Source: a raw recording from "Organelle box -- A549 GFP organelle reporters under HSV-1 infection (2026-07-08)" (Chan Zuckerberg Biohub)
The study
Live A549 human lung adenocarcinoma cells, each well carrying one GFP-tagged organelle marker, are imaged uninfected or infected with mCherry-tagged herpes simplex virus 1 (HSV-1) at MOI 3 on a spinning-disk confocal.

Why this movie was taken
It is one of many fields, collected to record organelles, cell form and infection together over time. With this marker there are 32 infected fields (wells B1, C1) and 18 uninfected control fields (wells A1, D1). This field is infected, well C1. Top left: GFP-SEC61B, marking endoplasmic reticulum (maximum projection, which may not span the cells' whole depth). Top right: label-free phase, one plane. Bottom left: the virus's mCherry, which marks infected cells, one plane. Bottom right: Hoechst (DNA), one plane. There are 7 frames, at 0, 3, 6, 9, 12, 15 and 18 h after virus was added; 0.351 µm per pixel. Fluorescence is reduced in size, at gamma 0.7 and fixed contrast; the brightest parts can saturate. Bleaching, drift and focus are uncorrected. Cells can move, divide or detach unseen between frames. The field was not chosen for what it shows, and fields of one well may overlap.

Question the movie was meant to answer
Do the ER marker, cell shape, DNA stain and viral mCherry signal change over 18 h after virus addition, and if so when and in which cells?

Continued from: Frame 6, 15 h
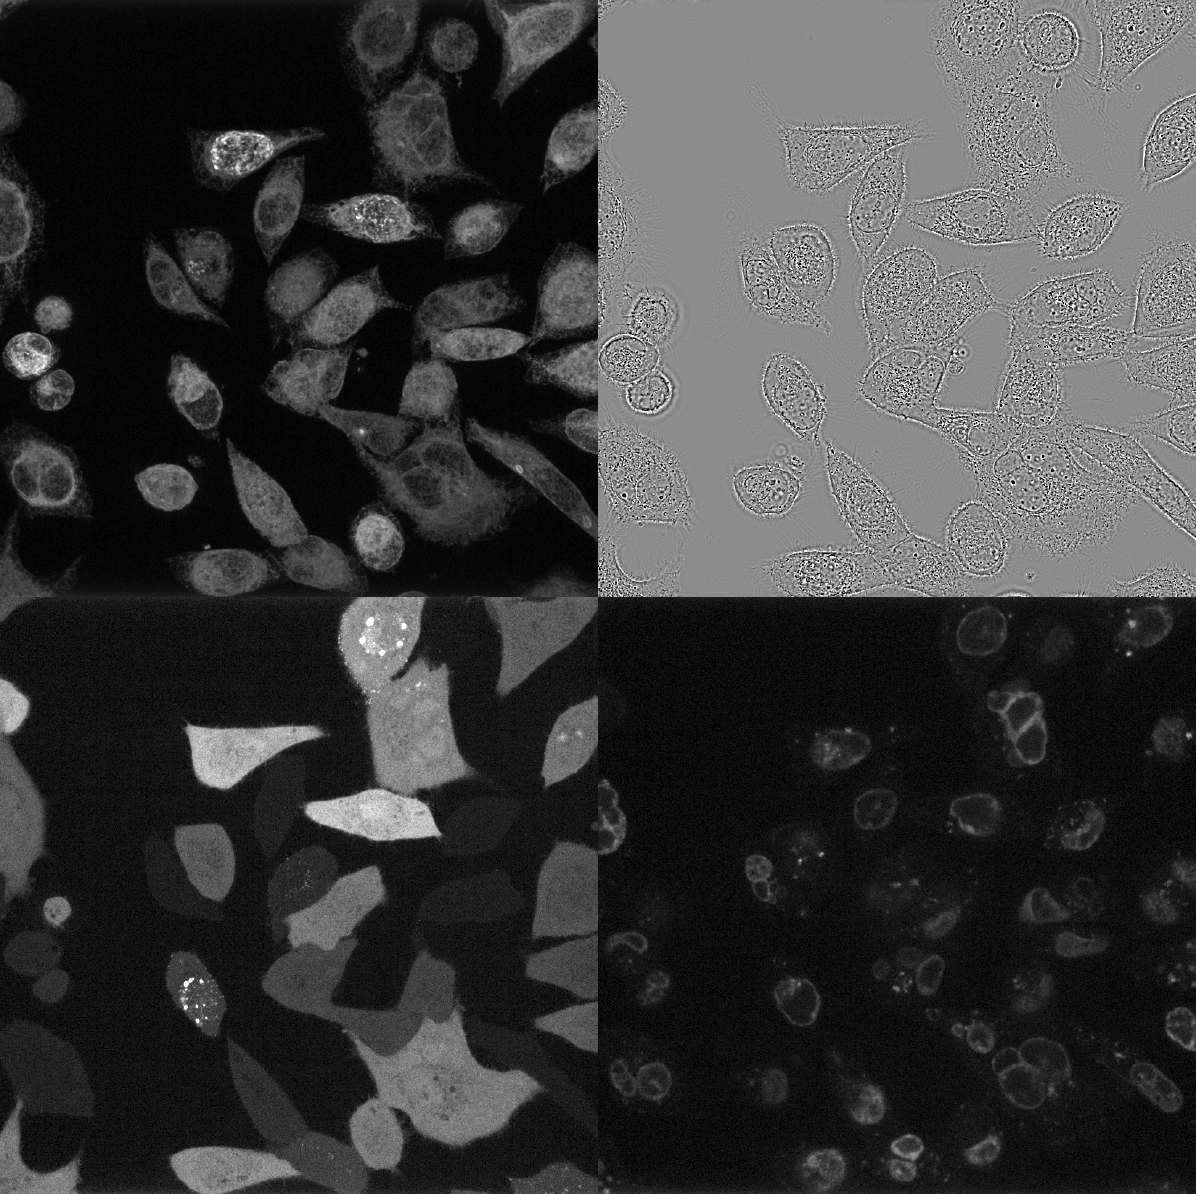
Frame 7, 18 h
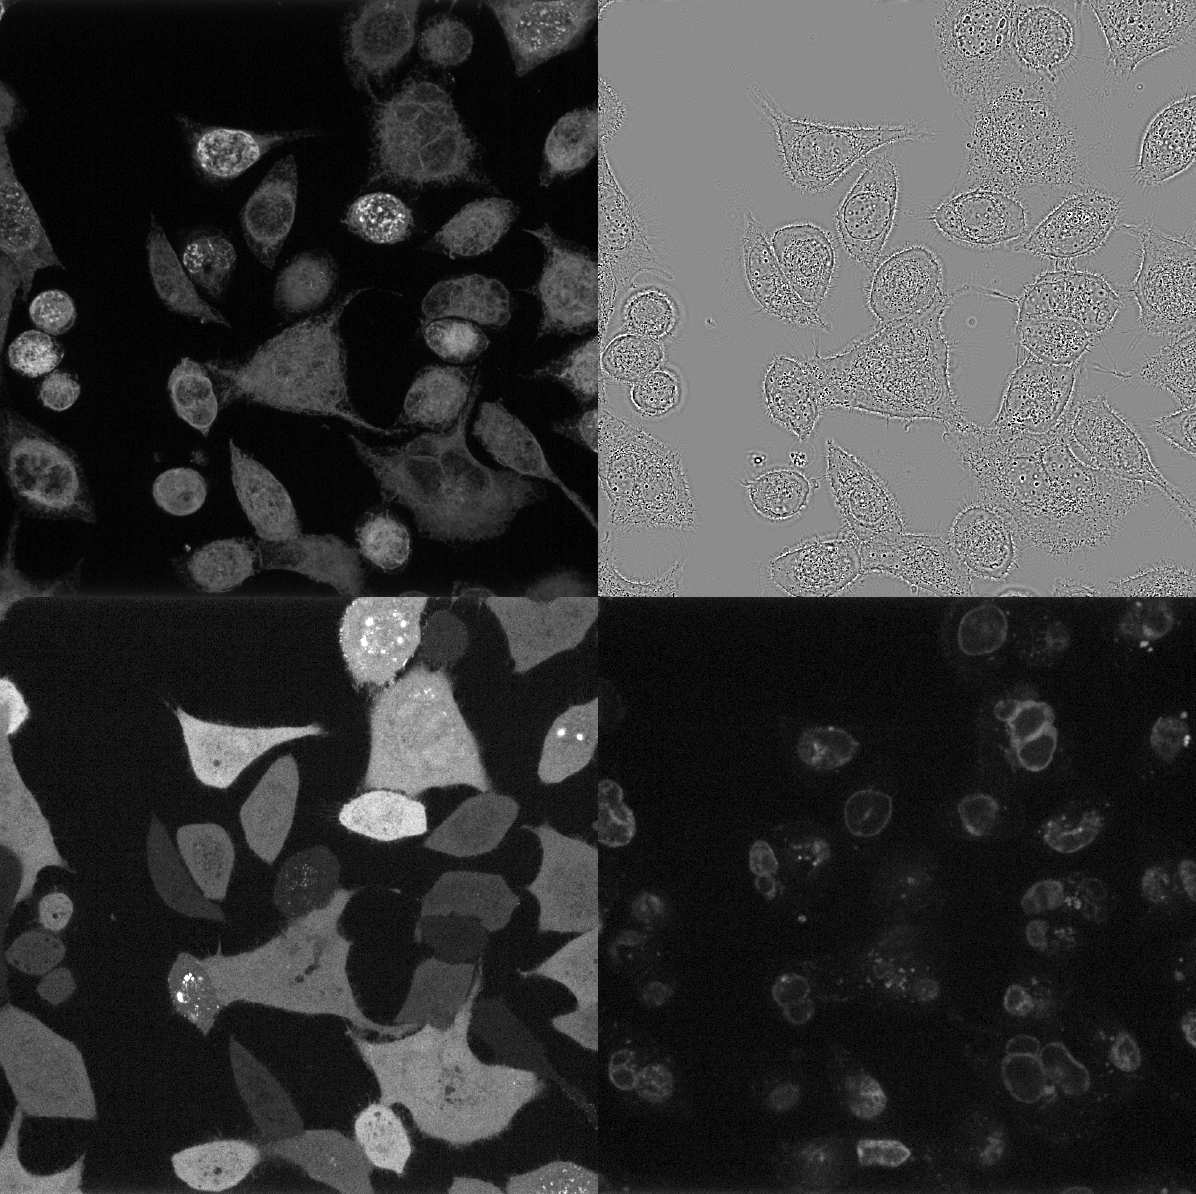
Infected neighbours now probably fuse further. The central pair that already matched in mCherry at 15 h and a brighter third cell above it are replaced by one large cell with even mCherry, continuous SEC61B and no internal borders in phase. Its area is close to the sum of the three, and its mCherry lies between the two earlier levels, somewhat above a simple average, as mixing plus continued synthesis would give. SEC61B is now even across it, so the ER seems to have merged after the cytoplasm. HSV-1 gB, gD and gH/gL, made at the ER, can drive such fusion when they reach the surface. The nuclei are too blurred in Hoechst to count, and 3 h leaves room for migration or overlap. The oval cell with mCherry bodies touches the large cell yet keeps a visible boundary, so contact alone does not mix contents.

ER clumping spreads: SEC61B puncta strengthen in the moderately mCherry-positive cell beside a thin neighbour, and appear in the upper-corner cell and a small clustered cell. The multinucleate, lobed-nucleus and upper-edge cells stay reticular; the last two are now as mCherry-bright as the triangular cell. The spindle cell retracts into an oval, leaving fine fibres, whereas the triangular cell stays spread. Late expressors still brighten, including the previously negative sphere beside the upper-edge cell.

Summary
HSV-1 turns these A549 nuclei into sites of viral gene expression and draws on the ER for membranes and glycoproteins. At 0 and 3 h, mCherry is undetectable and the ER is mostly lacy. At 6 h, at least six cells express mCherry faintly while many more contract. By 9 h, early expressors are bright, more cells are round, and DNA lies at the rim of some nuclei, probably as replication compartments displace chromatin. From 12 to 15 h, expression spreads through nearly the whole field, consistent with staggered infections, although secondary spread could contribute late. DNA rims sharpen and some rounded cells respread. SEC61B gathers into puncta over or around the nucleus, first in the triangular cell by 12 h, then in the spindle cell and weakly in a moderate expressor by 15 h, and in several others by 18 h. Other strong expressors keep a reticular ER. Three neighbours probably fuse in two steps, two by 15 h and the third by 18 h. Most cells remain attached, so I saw no field-wide death.

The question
Largely answered. All four readouts change. mCherry answers most clearly: absent at 0 and 3 h, faint in a few cells at 6 h, then in about 33, 74, 93 and 98% of the cell-covered area at 9, 12, 15 and 18 h. Shape changes from 6 h, often before mCherry is detectable: cells cover 57% of the field at 3 h, 42% at 6 h and 35% at 9 h, and only some respread. DNA shifts to nuclear rims in some cells at 9 h and many at 15 and 18 h. Perinuclear ER puncta begin at 12 h in a subset of cells, mostly strong expressors.

Three uninfected fields (two wells) stay flat, fill in and keep dividing, with no mCherry and no comparable DNA rims or perinuclear ER puncta. Two more infected fields (wells B1 and C1) repeat the contraction and rims, and the puncta too. These changes therefore go with infection, though few wells were compared. Overall Hoechst dimming occurs in the controls as well and is not a sign of infection.

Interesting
Cells round without detectable mCherry, then many respread as it rises (6 to 15 h). Uninfected cells do not round, so handling alone is unlikely; early viral remodelling ahead of the reporter, or a response to the inoculum, could explain it. I am confident of the pattern and its link to infected wells, not of the mechanism. UV-inactivated virus and mock inoculum, imaged more often, would test it.

In the triangular and spindle cells, SEC61B puncta overlie the Hoechst nucleus (15 h), yet the upper-edge and lobed-nucleus cells reach the triangular cell's mCherry by 18 h with a reticular ER. The multinucleate cell is a weaker contrast, at only about half to two thirds of that level. A separate, mCherry-negative cell forms large SEC61B bodies at 9 to 12 h and loses them by 15 h, so not all ER condensation follows the reporter. The puncta could be folded nuclear envelope, stacked ER or aggregated GFP, and a projection cannot place them in depth. Z-stacks with lamin and endogenous ER markers, or correlative electron microscopy, would distinguish these.

Two neighbours of unequal mCherry reach the same level without a border (12 to 15 h), then join a brighter third in one evenly labelled cell (15 to 18 h), suggesting stepwise fusion. I am moderately sure, because the final nuclei are unresolved; another field of this well also forms a large multinucleate cell where separate cells stood. Frequent imaging of mixed cells carrying different cytoplasmic dyes, with or without a fusion inhibitor, would test it.

